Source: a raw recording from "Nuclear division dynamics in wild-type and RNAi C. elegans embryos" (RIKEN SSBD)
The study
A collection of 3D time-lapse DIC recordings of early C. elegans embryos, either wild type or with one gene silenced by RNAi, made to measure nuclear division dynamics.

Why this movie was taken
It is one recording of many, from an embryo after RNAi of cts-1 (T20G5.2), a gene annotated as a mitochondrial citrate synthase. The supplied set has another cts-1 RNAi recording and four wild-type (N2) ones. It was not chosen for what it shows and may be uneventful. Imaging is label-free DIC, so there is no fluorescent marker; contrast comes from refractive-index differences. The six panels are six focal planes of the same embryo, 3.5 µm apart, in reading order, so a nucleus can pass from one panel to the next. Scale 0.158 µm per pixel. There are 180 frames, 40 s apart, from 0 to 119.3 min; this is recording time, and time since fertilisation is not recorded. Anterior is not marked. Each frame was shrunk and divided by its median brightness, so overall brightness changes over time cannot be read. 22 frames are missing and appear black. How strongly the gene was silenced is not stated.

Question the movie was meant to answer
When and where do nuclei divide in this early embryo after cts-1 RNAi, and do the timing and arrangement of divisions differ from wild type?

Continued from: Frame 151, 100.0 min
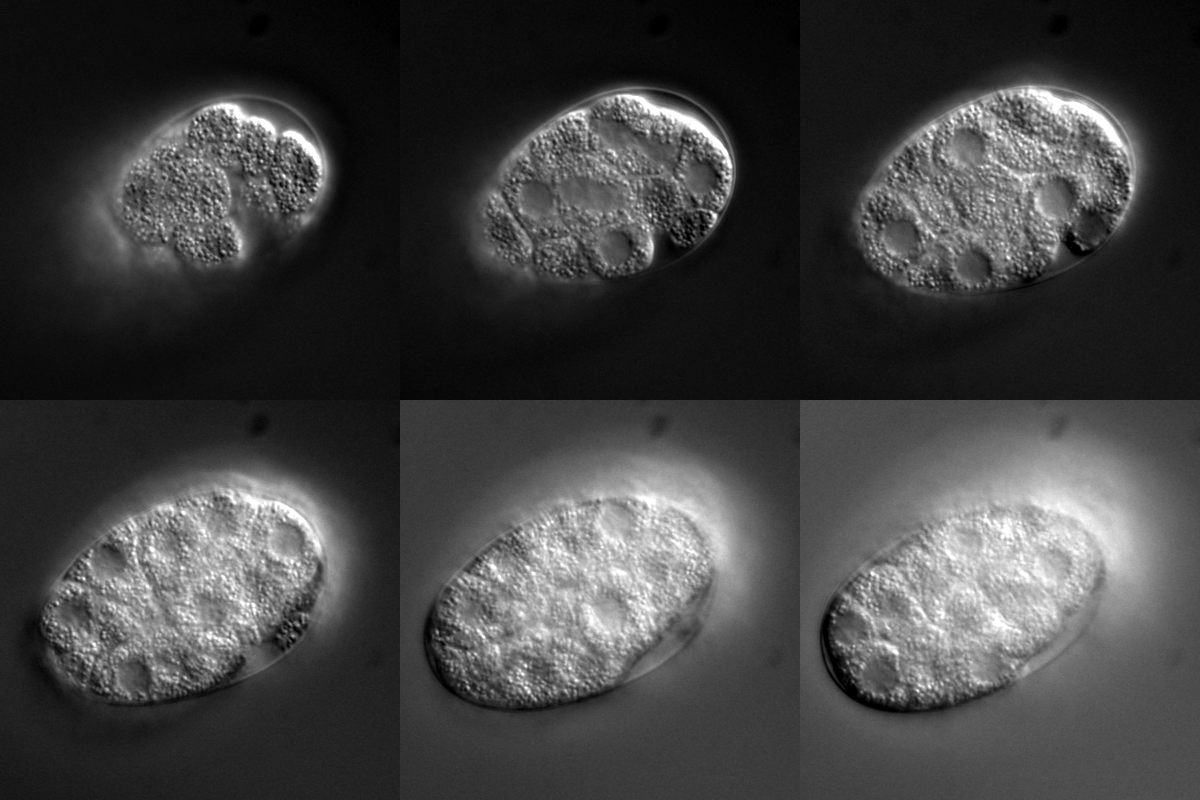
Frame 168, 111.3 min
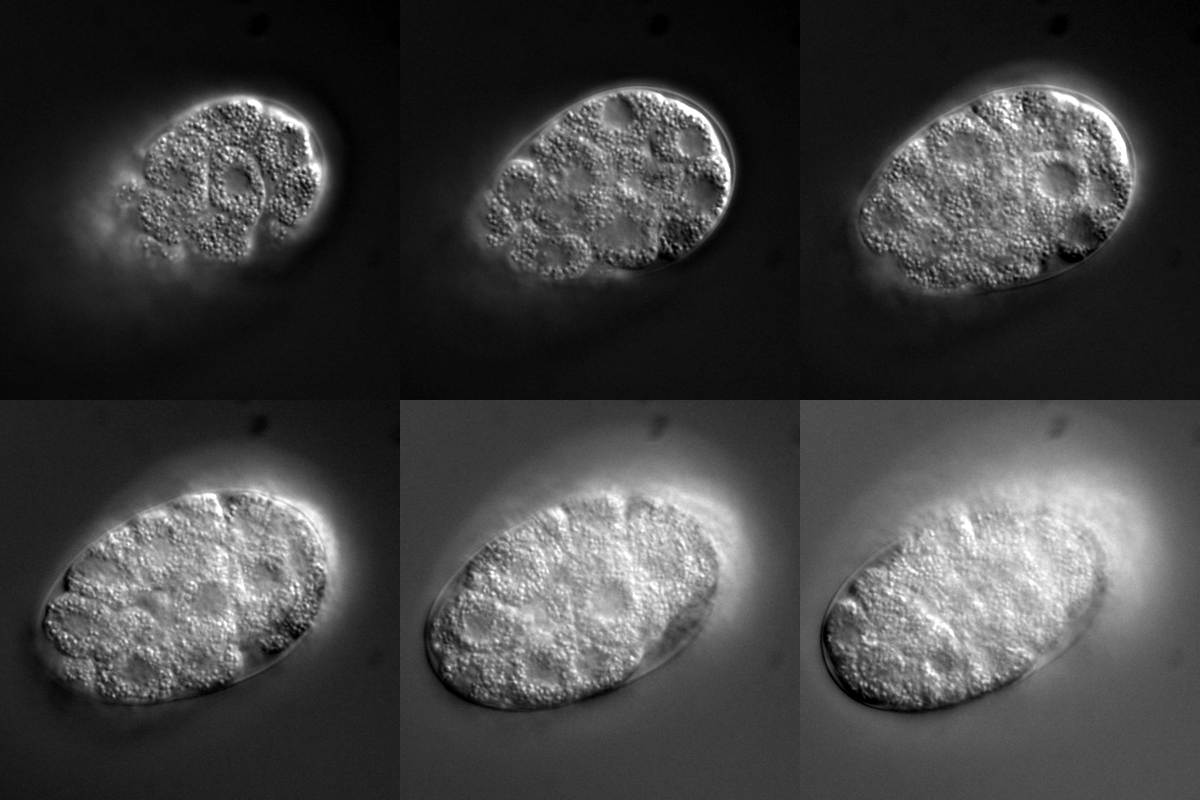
The embryo is closing over its probable gastrulation site, then the AB lineage begins a broad mitotic round. The hollow narrows by 104 min to a slit, and by 108–109.3 min an oval cell with a sharp nucleus fills much of the shallowest plane beside it. A neighbour has probably spread over the ingressing E daughters, though a slit remains. The deep E nucleus stays intact in the fifth plane, consistent with a prolonged E-daughter cycle.

The central C daughter's clear zone resolves by 104–105 min, when a smaller nucleus appears beside its intact neighbour, so that cell probably divided.

Most anterior nuclei stay sharp to 107.3 min, then blur; by 111.3 min third-plane outlines have faded and anterior and dorsal clefts have opened. This is the AB round. It comes about 32 minutes after the previous AB cleavage. In three N2 recordings where I could score it, the same cycle lasts about 24–27 minutes, so the AB lineage is now running roughly a quarter to a third slower than wild type. Limited energy after cts-1 RNAi could do this, but a cooler stage or a stressed embryo could contribute.

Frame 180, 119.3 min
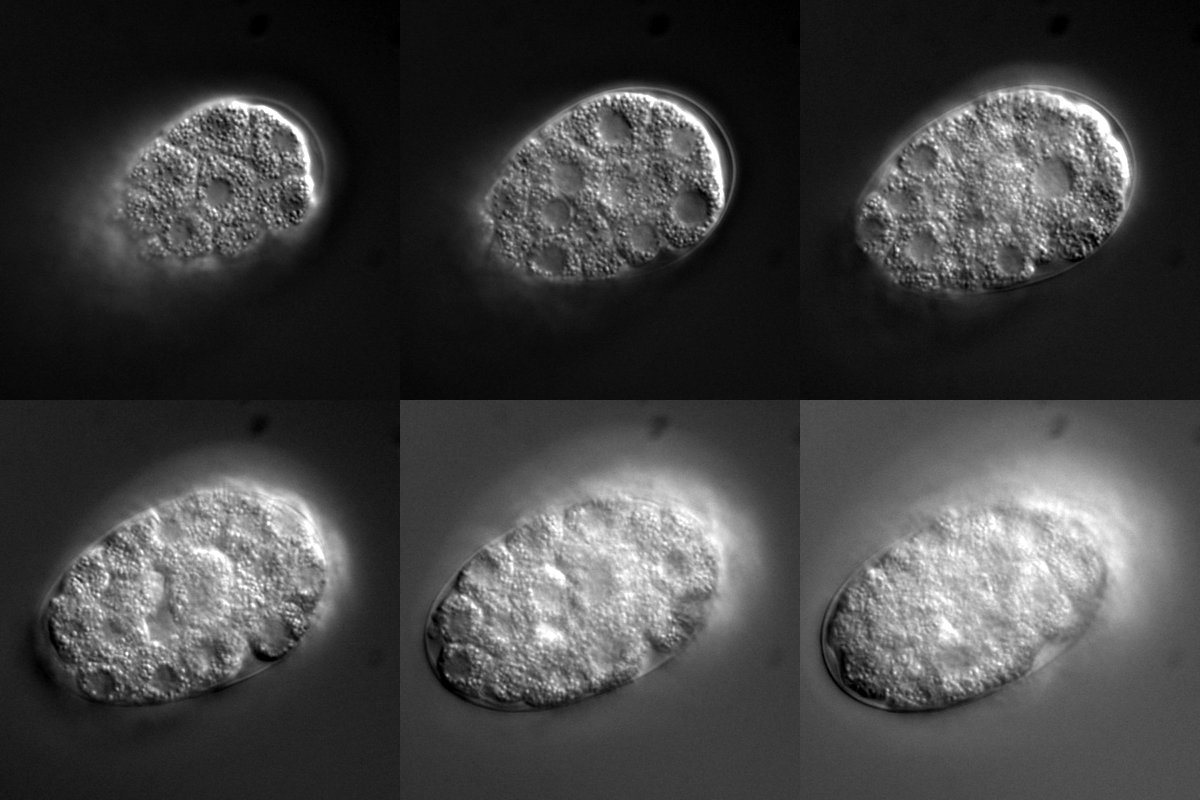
The AB descendants finish their mitotic round and return to interphase, in wild type the step to 32 AB cells. Hazy zones present at 111.3 min give way to smaller cells, and by about 115–119 min small, crisp nuclei reappear anteriorly and ventrally in the second and third planes.

The internalised E daughter probably starts dividing. Its large nucleus is sharp in the fourth plane from 112.6 to 116.6 min, then becomes a broad, poorly bounded clear zone ringed by granules by 118–119.3 min. No plane holds a sharp outline, so envelope breakdown is likelier than defocus. A large nucleus in the third plane, probably its sister's, stays intact. Breakdown comes about 53 minutes after E divided, after ingression as in wild type but late: the wild-type E daughters' cycle is about 42 minutes (PMC4152275).

The surface slit has largely disappeared, consistent with neighbours sealing over the site, while a gap widens deep beside the E cell, probably the small blastocoel.

The recording ends with lineage order and arrangement normal, but with late AB and E cycles about a quarter to a third longer than wild type. Reduced citrate synthase could explain that, though nothing here reports ATP.

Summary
Each blastomere cycles between interphase, when a nuclear envelope excludes granules, and mitosis, when spindle and furrow split the cell. Inherited polarity and cell contacts probably set each lineage's pace and division axis. The joined pronuclei (0 min) centred and rotated, and the zygote furrowed by 6.7–7.3 min. AB cleaved at about 22 min and P1 by 24.7 min, giving a rhomboid four-cell embryo with ABp and EMS in contact (27.3 min). The AB daughters cleaved near 38 min, EMS by 43–44 min and P2 by 46–48 min. Later AB rounds cleaved near 56, 79 and 111 min, while E divided around 65 min, C near 72 min, P3 near 80 min and the C daughters near 100–104 min. Both probable E daughters kept large intact nuclei and sank, while a posterior-ventral hollow opened (93–100 min) and then closed, consistent with gastrulation. By 119.3 min most cells had small interphase nuclei, and the deeper E daughter was probably entering mitosis.

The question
Division order and arrangement match wild type: AB before P1, AB daughters before EMS and P2, then the AB cells, MS and E, C and P3. Timing does not. The first cycle is nearly normal (zygote to AB furrow about 15 min, against 14 in N2), but successive AB cycles take about 16, 17, 23 and 32 min here against roughly 13–15, 14–16, 17–19 and 24–27 min in N2. The E daughters' cycle also seems long. The other cts-1 RNAi recording is slower still: its AB cycles take about 17, 22 and 33 min, and no further AB round was recognised by 119 min. Two embryos slower than all the N2 embryos, to different degrees, fit a cts-1 effect of variable strength. Temperature is not given and the N2 recordings were made in a different year, so a cooler stage is possible; it should lengthen early and late cycles in proportion, which was not seen here. Deepest-plane lineages and most AB identities after about 56 min remain provisional.

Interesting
1. AB cycles slow progressively relative to N2, from almost no difference at first to about a quarter to a third. Early divisions may run on maternal enzyme, ATP or citrate that is then used up, or the checkpoint may respond to metabolic stress. The slowing is fairly certain, its cause uncertain. Test it with temperature-matched N2 lineages, more cts-1 embryos, and CTS-1 and ATP measurements in the same embryos.

2. The two presumed E daughters behaved differently: one nucleus sank about a plane near 80 min and then stayed intact in the third plane, while the other reached the fifth plane by 98 min and lost its outline by about 119 min. This could mean sequential ingression and asynchronous mitosis, or misidentification. Confidence is moderate. Test it with an endoderm reporter, membrane and histone markers, and longer recording.

3. ABa's nucleus moved deeper after division, then returned by 30.7 min while neighbouring nuclei held focus. It may have been recentred by microtubules and dynein, or carried by a tilting cell. The shift is fairly certain, the mechanism not. Test it with labelled centrosomes and membranes and acute dynein inactivation, in N2 and cts-1 RNAi embryos.

